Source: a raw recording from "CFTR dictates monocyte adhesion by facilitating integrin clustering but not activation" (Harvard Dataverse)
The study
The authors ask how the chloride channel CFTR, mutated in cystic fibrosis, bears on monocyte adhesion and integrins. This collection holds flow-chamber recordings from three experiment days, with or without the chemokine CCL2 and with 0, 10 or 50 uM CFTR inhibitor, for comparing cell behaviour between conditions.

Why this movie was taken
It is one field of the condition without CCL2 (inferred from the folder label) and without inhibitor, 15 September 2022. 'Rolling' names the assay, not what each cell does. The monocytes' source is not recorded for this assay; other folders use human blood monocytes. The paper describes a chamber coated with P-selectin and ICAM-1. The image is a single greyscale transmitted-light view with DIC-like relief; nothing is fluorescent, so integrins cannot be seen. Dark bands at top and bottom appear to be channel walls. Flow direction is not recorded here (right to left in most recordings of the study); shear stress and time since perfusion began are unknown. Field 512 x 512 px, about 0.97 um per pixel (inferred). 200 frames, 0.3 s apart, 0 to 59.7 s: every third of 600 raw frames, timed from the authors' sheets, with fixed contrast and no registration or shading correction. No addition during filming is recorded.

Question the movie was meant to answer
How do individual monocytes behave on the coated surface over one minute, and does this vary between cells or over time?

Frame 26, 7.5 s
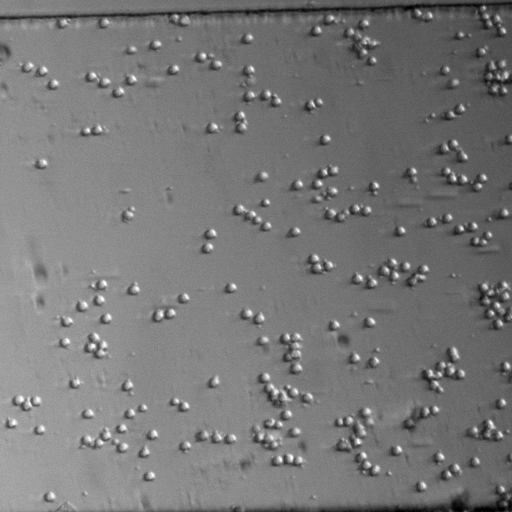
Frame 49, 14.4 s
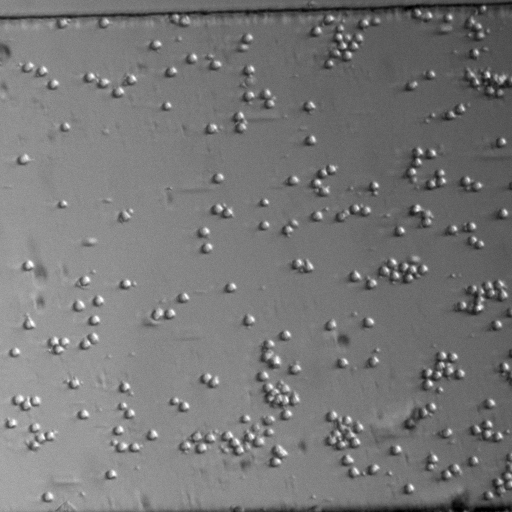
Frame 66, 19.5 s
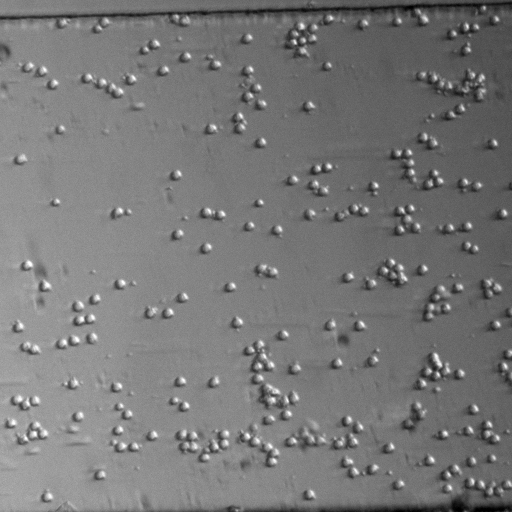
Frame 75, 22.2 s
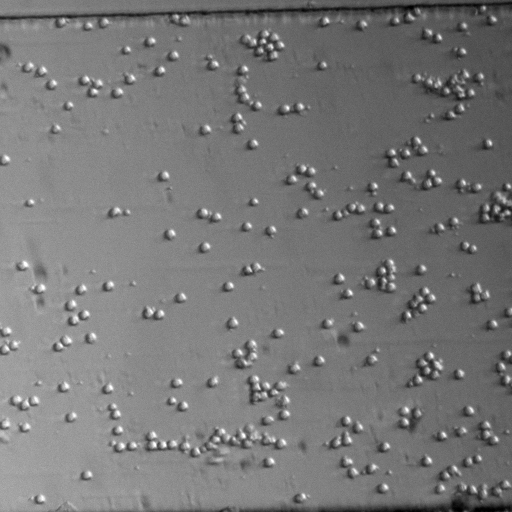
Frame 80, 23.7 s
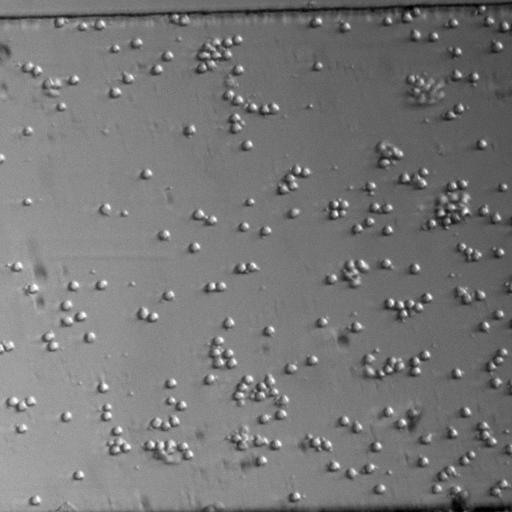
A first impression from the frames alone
Groups cycle between flat, slow rows and upright, fast bunches. Frames: groups repeatedly tip forward, land as a flat row that nearly stops, then fold up, smear and lunge. Bodies at the front swing down while rear cells are left behind. Inference: each group acts as one mechanical unit, and its speed depends on the number of surface-touching cells relative to the drag on raised cells. This would be a collective form of rolling, with whole cells taking the role that bonds play in single-cell rolling. The coupling is not absolute, because some flat rows broke up within a second or two.

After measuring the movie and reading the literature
Monocyte clumps tumble; no regular cycle shown
Loose clumps of monocytes carried by flow over an adhesive surface stall, pile up, lurch forward and come apart, but 54 clumps scored blind gave no sign that they stop by landing flat: 9 of 18 that had just changed looked piled up, against 1 of 18 that stayed still.

The tests that would decide the mechanism could not be run: side-view height, selectin blocking, known shear, and the raw 10 frames/s. What follows is behaviour, not cause.

Monocytes in this chamber often travel as loose aggregates, and these move strikingly. The mid-channel clump creeps, becomes a defocused smear at frame 87 and is back in focus about 42 px downstream 0.3 s later. A lower rosette stalls for about a second, then leaves in pieces. Objects larger than four cell areas had a higher median speed than single-cell-sized ones in the main movie (3.05 versus 1.52 um/s) and in five of five others. That comparison is only indicative: lunging groups are lost from tracks, while mask merging and an asymmetric search window inflate group steps.

The proposed cycle is not supported. Its 'upright, fast' example is mostly an in-focus rosette lying in the image plane, nearly still in frames 146-153 before it collapses. Row-like shape did not predict speed. Compact groups did move more at given size (partial rho 0.29 in main) and were more often disturbed next in six of six movies, but equally so in the preceding frame, so no order follows. Dim groups in any state were also disturbed more (15.8% versus 8.7% in main), as motion blur alone would give. An automatic dim-cell count predicted nothing in groups at rest, but it failed its check against the eye, so I do not use that null.

I scored stacking blind. Groups about to change leaned more stacked than groups at rest in both sets (AUC 0.67, p=0.06, 20 versus 20; 0.66, p=0.07, 18 versus 18), which favours the first reader. Stacking was clear in 9 of 18 groups that had just changed, 4 of 18 about to change and 1 of 18 at rest. If groups stopped by landing flat, the just-changed ones should be flattest. The result has limits: just-changed against about-to-change is unresolved (p=0.13), the main movie alone is not significant (p=0.16), newcomers count as change, and slower flattening is not excluded. One plane at 0.3 s cannot separate height from overlap or resolve faster events.

I favour irregular tumbling with exchange of cells; membership changes in most sequences, so a group is often not one unit. A weak effect of stacking remains possible.

The record does not mention group motion; the paper could not be opened. The nearest paper opened, PMC3553003, tested aggregate-grown tumour cells only after dissociation. What is left as new is a description in one cell type and one day's recordings, of low interest.

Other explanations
1. An ordered cycle in which surface-touching cells set group speed (about 12%). For: the blind pre-change lean, the solidity effect, and more movement of dim groups in any state. Against: just-changed groups are not flatter than those at rest; solidity is symmetric in time; aspect ratio does not predict speed; compact rosettes stall. Not excluded: flattening that takes longer than 0.3 s after a stop.
2. Collisions and crowding as the main cause (about 15%): cells pile onto slow cells and disperse. For: newcomers and departures are visible among the 20 disturbed patches (not formally counted), and a newcomer would itself raise the 'just changed' stacking score. Against: the large clump translates together, frames 86-88.
3. Motion blur or projection read as raised cells (about 3% as the whole story, certainly a contributor). Against: overlapping, defocused cells persist in stationary groups.
4. Scratches and debris trapping groups: seen in other2, but most groups are away from them.

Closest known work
Nearest opened: PMC3553003 (passages). Same: aggregate-grown cells and rolling on a selectin under flow. Differs: tumour cells, E-selectin, and dissociated to mostly single cells before the flow test, so group motion was not measured. What is left as new: a description of monocyte aggregates tumbling on a P-selectin/ICAM-1 surface, with no mechanism.
PMC13685610 (opened, passages): cites the CFTR work as the authors' own; actin cortex and integrin clustering; no returned passage on aggregates moving under flow.
Not opened, abstracts only: PMC4928115, rolling neutrophils make forward microjumps on P-selectin when a tether breaks, the nearest in mechanism but single-cell; PMC4474963, simulated neutrophils with pseudopods on P-selectin; PMC3281875, side-view flow around adherent leukocyte-tumour cell pairs.
Recalled, not found: neutrophil strings, multiparticle adhesive dynamics. Leads only.

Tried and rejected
- Speed versus dim fraction and sharpness, both time directions: dim rho -0.10 to 0.11; links lose the biggest lunges.
- Within-track correlations and lunge-triggered averages (14-32 onsets per movie): no consistent change before onset; sharpness -0.05 to -0.12 with both next and preceding step.
- Link-free disturbance score: counts newcomers and departures too; its solidity effect may reflect mask merging of unattached neighbours. Peak density was raised in groups just disturbed in main, other2 and other5 (backward AUC 0.59-0.63), but not clearly before disturbance.
- Dim-peak score as a measure of raised cells: failed its check against the eye and merged or missed a visible case (frame 84).
- First blind set admitted groups already moving (prior match 0.75-0.98); restricted to still ones, 10 movers and 18 rest, AUC 0.65. Second set required stillness. One scorer who knew the hypothesis; some patches repeat a group; three comparisons, uncorrected.
- Projection and excerpting: one focal plane cannot separate height from in-plane overlap, and blur comes with speed. Every third raw frame is kept, so flattening or lunging inside 0.3 s is unseen and could hide an order of events.

